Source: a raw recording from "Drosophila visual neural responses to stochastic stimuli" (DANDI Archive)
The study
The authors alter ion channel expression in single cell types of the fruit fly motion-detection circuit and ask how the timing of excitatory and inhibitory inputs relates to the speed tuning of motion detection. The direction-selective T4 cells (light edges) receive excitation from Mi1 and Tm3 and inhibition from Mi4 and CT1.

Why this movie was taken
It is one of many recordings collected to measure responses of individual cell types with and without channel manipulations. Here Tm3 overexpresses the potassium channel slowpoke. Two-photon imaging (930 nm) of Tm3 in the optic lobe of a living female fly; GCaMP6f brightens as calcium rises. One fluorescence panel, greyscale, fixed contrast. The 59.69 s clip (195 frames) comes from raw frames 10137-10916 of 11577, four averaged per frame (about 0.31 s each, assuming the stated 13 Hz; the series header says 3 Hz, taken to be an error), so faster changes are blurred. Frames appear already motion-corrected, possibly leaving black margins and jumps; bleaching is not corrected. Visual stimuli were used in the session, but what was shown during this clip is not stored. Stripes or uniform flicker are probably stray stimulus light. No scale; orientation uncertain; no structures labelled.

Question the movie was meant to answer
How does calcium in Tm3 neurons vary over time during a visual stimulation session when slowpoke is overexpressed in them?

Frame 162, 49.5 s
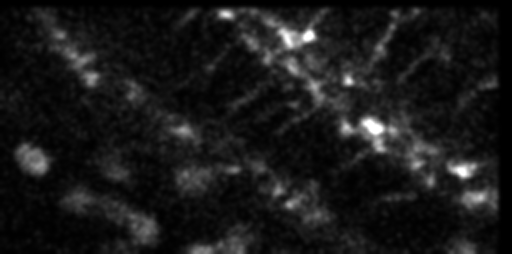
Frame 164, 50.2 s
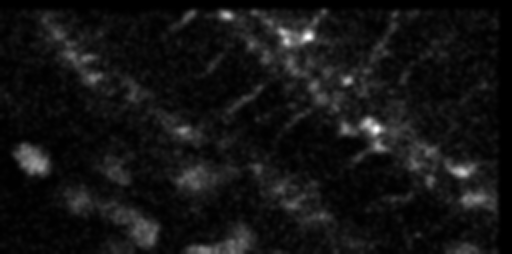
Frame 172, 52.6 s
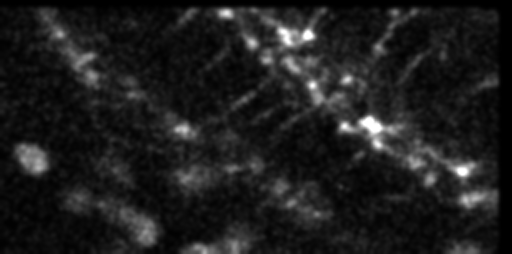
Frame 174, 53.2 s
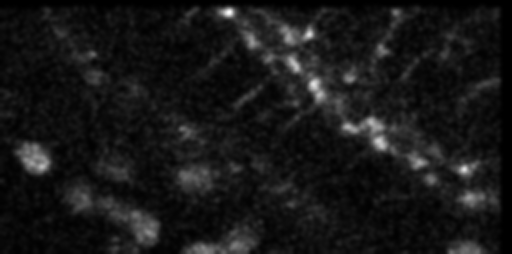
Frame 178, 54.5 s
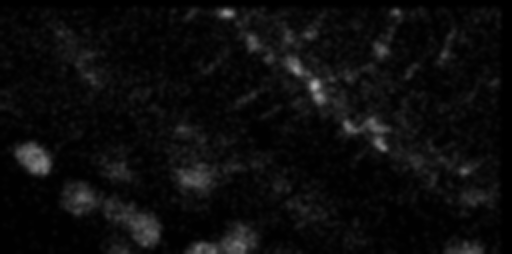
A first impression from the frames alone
One edge of the main band holds calcium under steady bright light while the rest of the band unloads. Seen: all sites load at 52.6 s. By 53.2-54.5 s the central, paired and far-end varicosities fade, leaving a line of swellings along the edge facing the strand. The spot at the upper end joins this line, so the behaviour spans several columns. The same edge stands out at 3.4-4.9, 33.2, 37.2 and 44.3 s, after flicker stops, and is gone by 56.0 s in probable darkness. Inference: a sublayer of Tm3 terminals may carry a sustained light signal while the neighbouring arbor carries change, through local calcium channels, slower clearance or presynaptic input. A second labelled cell type or a light-locked depth shift could look the same.

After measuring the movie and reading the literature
A thin layer keeps signalling during steady light
In one fly and one bright episode, calcium stayed high along a thin edge of a nerve layer for about one and a half seconds of apparently steady light and fell when the light went off, while the neighbouring part responded only briefly; whether this edge belongs to Tm3 neurons or to another labelled cell type is not known.

Four tests this claim needs could not be run: identifying the cells, a calcium-insensitive depth reference, a second light step, and an untreated Tm3 fly. The only replication available went against it: 0 of 1 testable movies, a NaChBac fly, showed the line. The two other slowpoke flies contain no comparable step. What follows is one event in one fly.

What is seen is clear. When background light steps up at frame 172, probably a bright screen, all layers fill with calcium. The core of the main band then falls from 835 to about 190 counts, below its quiet level. The strand-facing edge declines to 420-520 and stays there until the background drops at frame 178, then reaches 143 two frames later. In steady bright, 10 of 10 edge spots were above their quiet level and 11 of 11 core spots below it. Those groups were drawn after seeing the event, so 47 automatically found spots were ranked using earlier frames only. The light-level criterion was met by 11 of 15 top-ranked, 7 of 15 middle and 0 of 17 bottom spots. The division is real but graded. Edge/core was also higher in 5 of 5 quiet periods than in 5 of 5 flicker periods.

Simple artefacts explain it poorly. The tissue shifts about one raw pixel during the event, but linear fits predict a ratio of 1.21 at most, against 2.19. A depth change is not excluded. Single-exponential slow clearance fails. Stray light is too weak. Averaging and smoothing would blur rather than create the difference.

The mechanism and cell type are untested. Four fibre swellings beyond the band also follow light, while four shafts do not. In earlier frames three swellings share residual activity with the edge (r=0.74). Together with published transient Tm3 and sustained Mi4 responses, this favours a second labelled cell type, at 45%. Against that, shafts share residual activity too (0.35 and 0.43), and the edge responds with the core in flicker. A Tm3 compartment remains at about one in three. 'Terminals' is not supported, since the band may be a middle layer (inference).

The nearest paper opened, PMC12672718, reports sustained and transient cell types without layer-resolved signals. What could be new is a sustained edge within Tm3-labelled tissue, if it is Tm3. The source paper could not be opened; its record is silent. No slowpoke effect is claimed. Sparse labelling with repeated long light steps and volumetric imaging would decide.

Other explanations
1. A compartment of Tm3 (local channels or layer-specific input), 33%.
- For: shared flicker response; edge-shaft residual r=0.35.
- Against: 4 of 4 shafts do not sustain, though calcium can be local to swellings, so this is weak. 'Terminals' is unproven: fibres leave both sides of the band, which may be a middle layer (inference).

2. Depth or lateral shift locked to the light, 15%.
- For: somata shift about -2 px (one raw pixel) in frames 174-178; edge/core correlates with shift at about -0.4 elsewhere; frames 119-120, also shifted, have the highest other ratios (1.48, 1.37).
- Against: linear fits predict only 1.21 (quiet) or 0.80 (flicker) against 1.42-2.37; the soma pattern matches the mean at 0.97-0.98; the spots are predicted from other frames. Non-linear depth effects are not excluded.

3. Slow indicator clearance alone, 4%: rejected by the fit and by the fall after light-off. Only single-exponential versions were tried.

4. Stray light or display scaling, 3%: the background rise is about 15 counts, the edge-core difference about 250.

A slowpoke effect cannot be judged.

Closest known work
Nearest: PMC12672718 (passages opened). It replots and models step responses: Tm3 and Mi1 transient, Mi4, Mi9 and Tm9 sustained. Same: sustained and transient signals coexist in this pathway. Differs: one compartment per cell, no layer-resolved signal. What is left as new: a sustained signal confined to one edge within Tm3-labelled tissue, in one fly, and only if it belongs to Tm3.

PMC8967382 (passages opened): L1 axons carry transient contrast and sustained luminance components. Differs: L1's sustained component falls with luminance; here it rises.

PMC8371135 (passages opened): cites strong CT1 compartmentalisation; Tm9 sustained, Tm4 transient. OFF pathway.

PMC5435463 (passages opened): connectome of Mi1 and Tm3 input to T4 in M10; anatomy.

PMC11450186 (passages opened): luminance gain around Tm9 and Dm12; no Tm3 result in the passages.

Layer-by-layer Tm3 imaging papers outside the open collection could not be checked.

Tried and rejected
Rejected: linear lateral motion; single-exponential slow clearance; stray-light addition.

Went against or weakened the reading:
- No edge line in the one comparable movie.
- The motion coincides with the event; ratio against shift about -0.4 elsewhere.
- 7 of 15 middle-ranked spots also passed the light criterion, so the division is graded.
- Edge spot (430,180) kept only 0.39 of onset; (227,14) fell only to quiet level, 332, in the dark.
- Three off-edge spots, (267,59), (335,101) and (289,86), had bright-dark above 0.5 with low retention; (293,103) on a strand-side fibre was fully sustained.
- In principal components, the map loaded on components 1 and 3 (0.77, -0.70) more than 2 (0.49): no single clean mode.
- Many quiet frames have edge and core about equal.
- Shaft residuals correlate with both edge and nodes.

Not claimed: the strand's inverse levels (bright 125, quiet 189, dark 251), one event, possibly rebound.

Technical: first kernel script failed and was rerun; colour scale failed in a check.

Processing of the raw data. Four-frame averaging and 1 px smoothing blur time and adjacent spots but would reduce, not create, a difference lasting 5 frames. Excerpting leaves only this one event. A single optical plane cannot exclude a depth change. Stored motion correction leaves one-pixel shifts. Contrast is fixed within the movie.

